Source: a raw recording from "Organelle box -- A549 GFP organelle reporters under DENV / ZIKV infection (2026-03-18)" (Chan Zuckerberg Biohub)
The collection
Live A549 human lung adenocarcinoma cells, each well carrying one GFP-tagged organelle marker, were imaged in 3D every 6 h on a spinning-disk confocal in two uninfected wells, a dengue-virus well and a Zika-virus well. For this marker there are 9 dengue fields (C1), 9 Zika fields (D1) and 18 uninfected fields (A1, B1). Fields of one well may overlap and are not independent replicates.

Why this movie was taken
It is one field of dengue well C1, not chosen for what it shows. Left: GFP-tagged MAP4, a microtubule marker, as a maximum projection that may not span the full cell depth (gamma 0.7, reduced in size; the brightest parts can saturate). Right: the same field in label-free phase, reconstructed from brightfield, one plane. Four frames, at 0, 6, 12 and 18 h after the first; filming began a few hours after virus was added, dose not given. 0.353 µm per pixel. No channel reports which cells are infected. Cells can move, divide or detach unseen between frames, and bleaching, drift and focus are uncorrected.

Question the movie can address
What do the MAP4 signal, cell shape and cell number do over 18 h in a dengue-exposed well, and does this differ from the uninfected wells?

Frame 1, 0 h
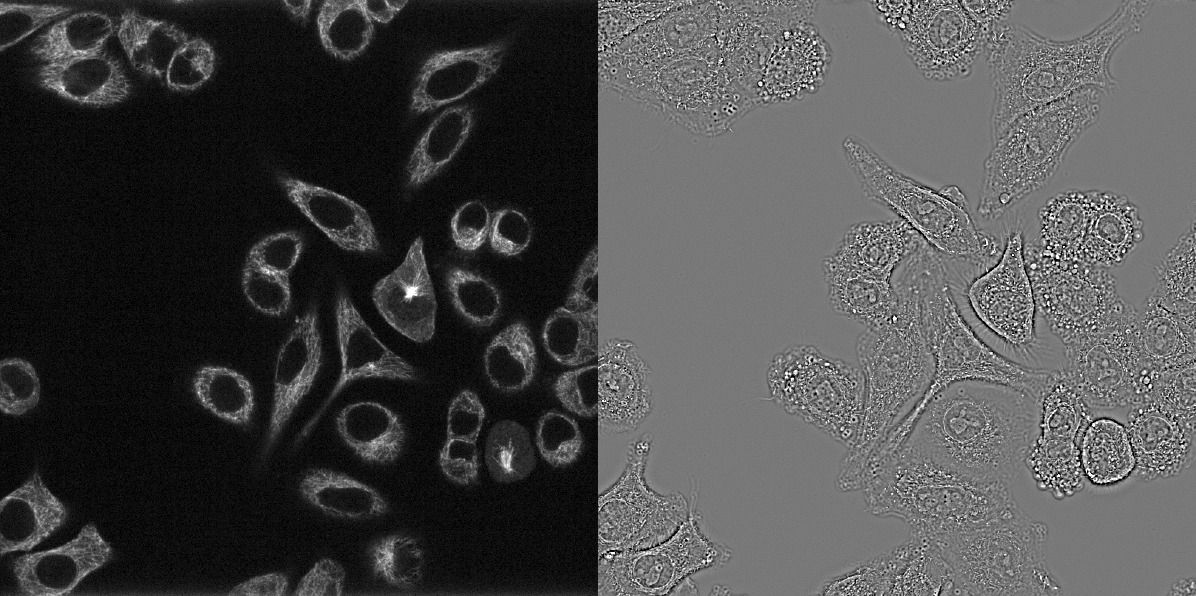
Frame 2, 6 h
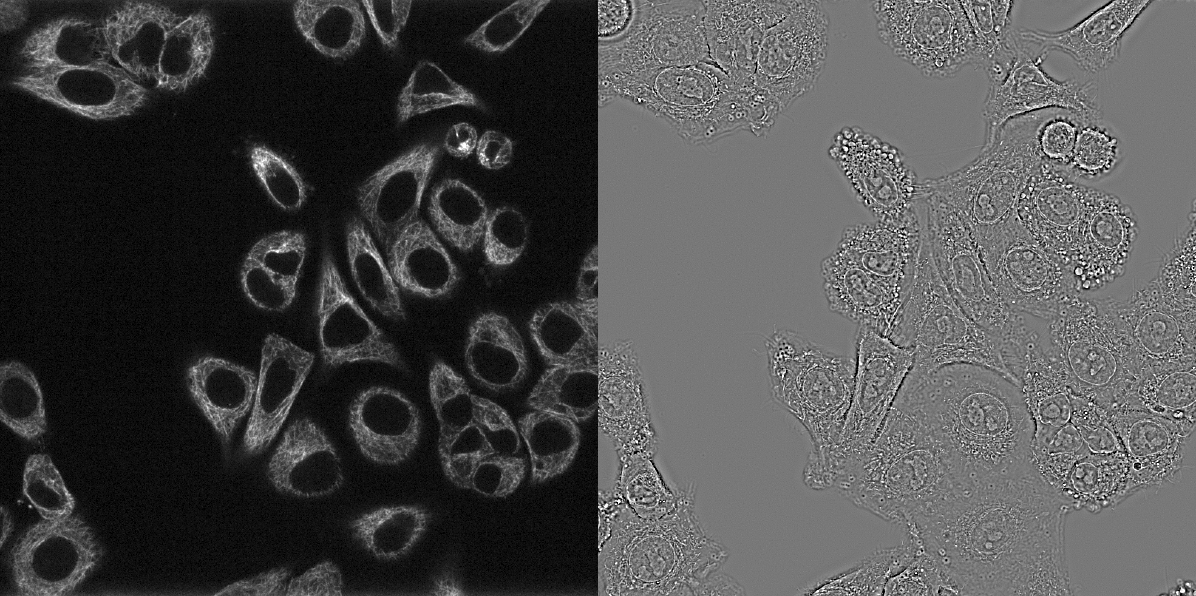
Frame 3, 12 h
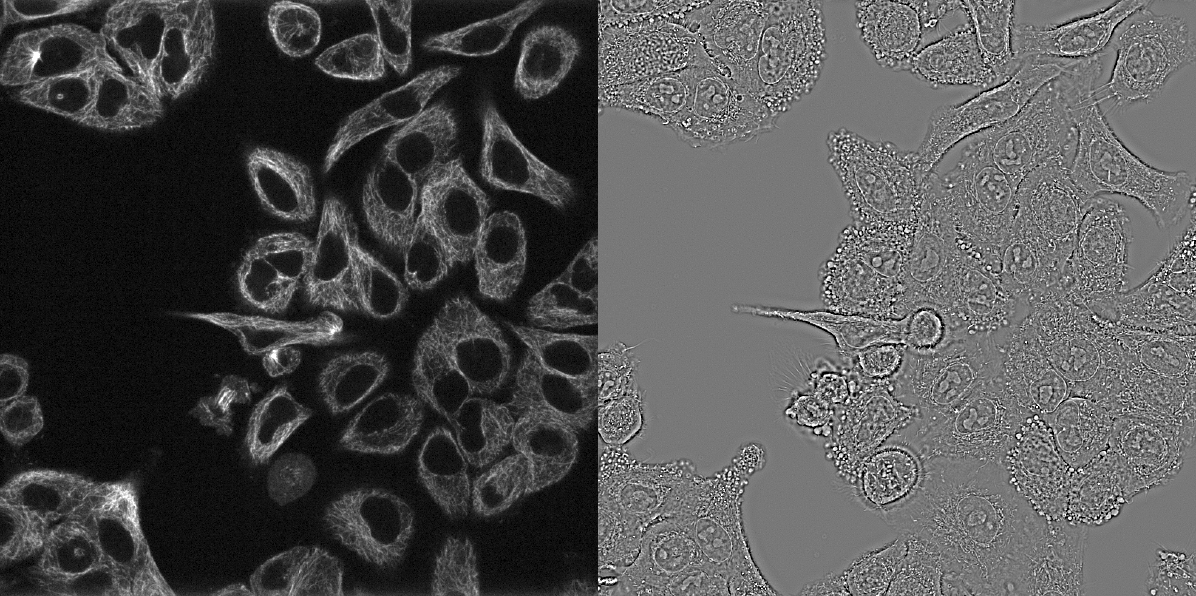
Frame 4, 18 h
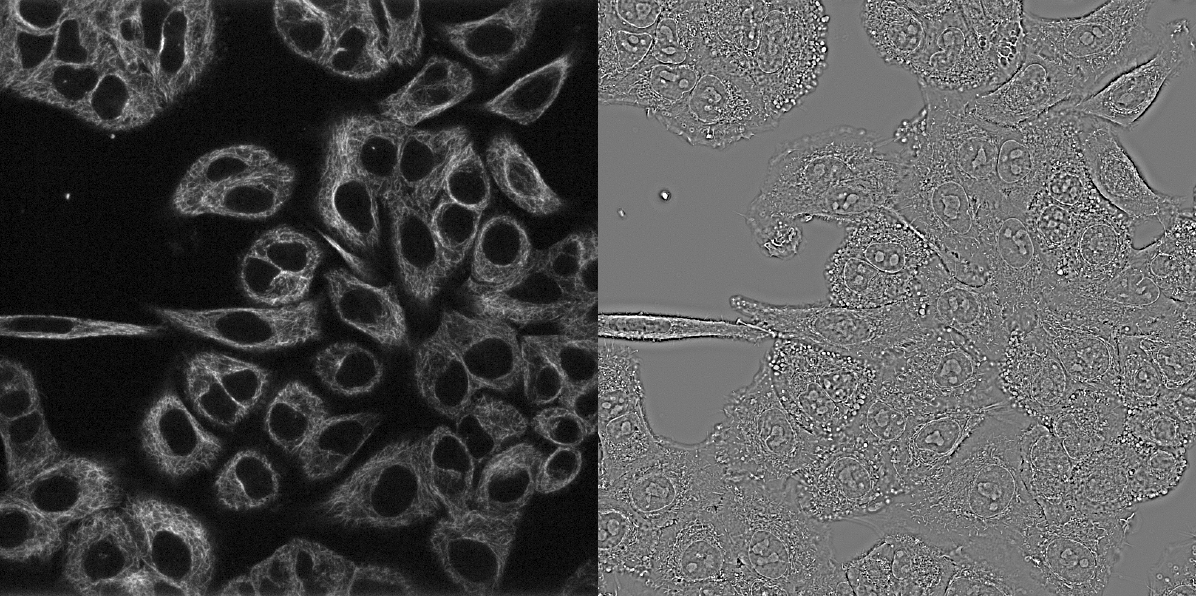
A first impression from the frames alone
A late-division figure may have become a new two-nucleus cell: possible failed cytokinesis during filming. Frames: at 12 h a two-lobed, heavily blebbing body carries parallel MAP4 bands like a spindle midzone. At 18 h almost the same spot holds two dark nuclear spaces with a thin, straight MAP4 line between them, and phase shows what looks like one continuous granular outline around both. This resembles the older two-nucleus cell just above it, which the notes treat as stable. Knowledge: furrow regression leaves binucleate cells, and strong blebbing in anaphase can accompany unstable furrows. Inference: the movie may show how such a cell arises. Two tightly apposed sisters, or a neighbour replacing a dead body, would look similar.

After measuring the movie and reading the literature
Dividing cell, then a two-nucleus pair; failure unproven
A cell caught late in division is followed six hours later by two nuclei side by side that seem to share one body, but such pairs followed 12 of 21 division figures, in uninfected wells as well, so failed division is not shown.

The tests that failed cytokinesis needs, a membrane between the nuclei in 3D or minute-scale tracking, cannot be run on these images. My substitute test, MAP4 line width and phase contrast, failed its positive control. So the interpretation stays undecided.

What is seen: at 12 h a cell at the free edge is in late division, two blebbing lobes joined by parallel MAP4 bars. At 18 h, 3.8 µm away and with nearly the same axis, two dark nuclear spaces flank a straight MAP4 line inside what looks like one granular outline. This is one event.

That they are the same cell is inference, about 70%. Position and axis fit, but six hours are unseen and neighbours at 12 h include another mitotic cell and two small rounded cells.

Whether it is one cell is weaker. I followed 21 division figures in six movies into the next frame (one reader, unblinded). In 12, nuclei lay side by side at the site; 4 had separated or probably separated and 5 were unclear. Of the 12, 4 showed a boundary or constriction and 7, this one included, did not. Side-by-side nuclei after division are therefore ordinary in these cells. Pairs lacking a visible boundary followed 4 of 7 uninfected figures and 3 of 11 dengue figures, so nothing points to the virus, though numbers are small and infection is unlabelled.

The controls cut both ways. In uninfected1_2 an isolated rounded cell is followed by two nuclei in one outline for 12 h, a cleaner version of the proposed event. But in uninfected2_5 a pair with the same line looks like two cells a frame later, and in the Zika field a pair with a clear phase boundary at 12 h shows none clearly at 18 h. Thus one phase plane, or overlap in the maximum projection, could make two sisters look like one cell.

Blebbing does not help: a blebbing late division occurs in an uninfected well, and polar blebs are normal in anaphase (PMC8065111).

Binucleate cells from furrow regression or re-fusion have been filmed with better labels (PMC11090133; PMC4891019). The record has no paper and says nothing on it.

Verdict: observation confirmed. Most likely ordinary sisters still pressed together (45%); failed cytokinesis 25%; other cells moved in 30%. The archive's 3D stack and virtual membrane channel at 18 h are the cheapest next check.

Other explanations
1. Furrow regression, one binucleate cell (25%). For: single outline, no trough, persistent uninfected1_2 analogue (1 event followed 12 h). Against: look-alikes prove or seem to be two cells. 2. Other cells moved in (30%). For: a rounded mitotic cell at (290,490), two small rounded cells at (330,325) and (285,355), and a granular-edged cell at (275,425) lie near at 12 h; about 11 nuclei are expected and about 11 seen at 18 h, assignable several ways (inference); the cell at (175,430), 18 h, has no clear ancestor and could be a daughter. Against: position and axis. 3. Dead or detached body: unlikely (<5% within rival 2); organised midzone, no debris. 4. Dengue-caused failure: no support; 4 of 7 uninfected against 3 of 11 dengue figures left pairs without a visible boundary. 5. Projection: overlap in the maximum projection, or a septum outside the one phase plane, could make two cells look like one; cannot be excluded.

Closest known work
Nearest: PMC11090133 (opened in passages): live human hepatocyte organoids; 5-8% of M phases give one binucleate cell by late furrow regression after a central spindle. Same proposed sequence; differs in cell type, membrane label and fine timing. Nothing is left as new here beyond one unresolved A549 example. PMC4891019 (opened in passages): chrysotile-treated RPE-1 and LC-HK2 daughters re-fuse into binucleate cells, once after 7 h in cytokinesis. PMC5438690 (opened in passages): failed cytokinesis in tumour spheroids, binucleate cells also counted in 2D. PMC8065111 (opened in passages): polar blebs occur in control anaphase. PMC11755469 (abstract only): two neighbours can be mistaken for one binucleate. PMC4546964 (searched inside): flavivirus-cytoskeleton review, one general mention of mitosis. PMC5303270, PMC5180086 (abstracts only): Zika mitotic defects in other cells.

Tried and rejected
Line width as a test for a boundary: the query, the uninfected mitosis-derived pair and a pair that later looks like two cells all gave 1.06 µm. Mean ridge-aligned phase also failed its positive control: the visibly separate 12 h cells gave 111-127, no deeper than the query. A dark trough was clear only in another pair (minimum 81). Nuclear-area thresholding leaked. Phase-panel drift estimates were unreliable and GFP correlation poor, because cells move. My first estimate of failed cytokinesis (35-40%) was lowered after the division-fate count. Of 24 candidate crops, 3 were discarded as not usable division figures.

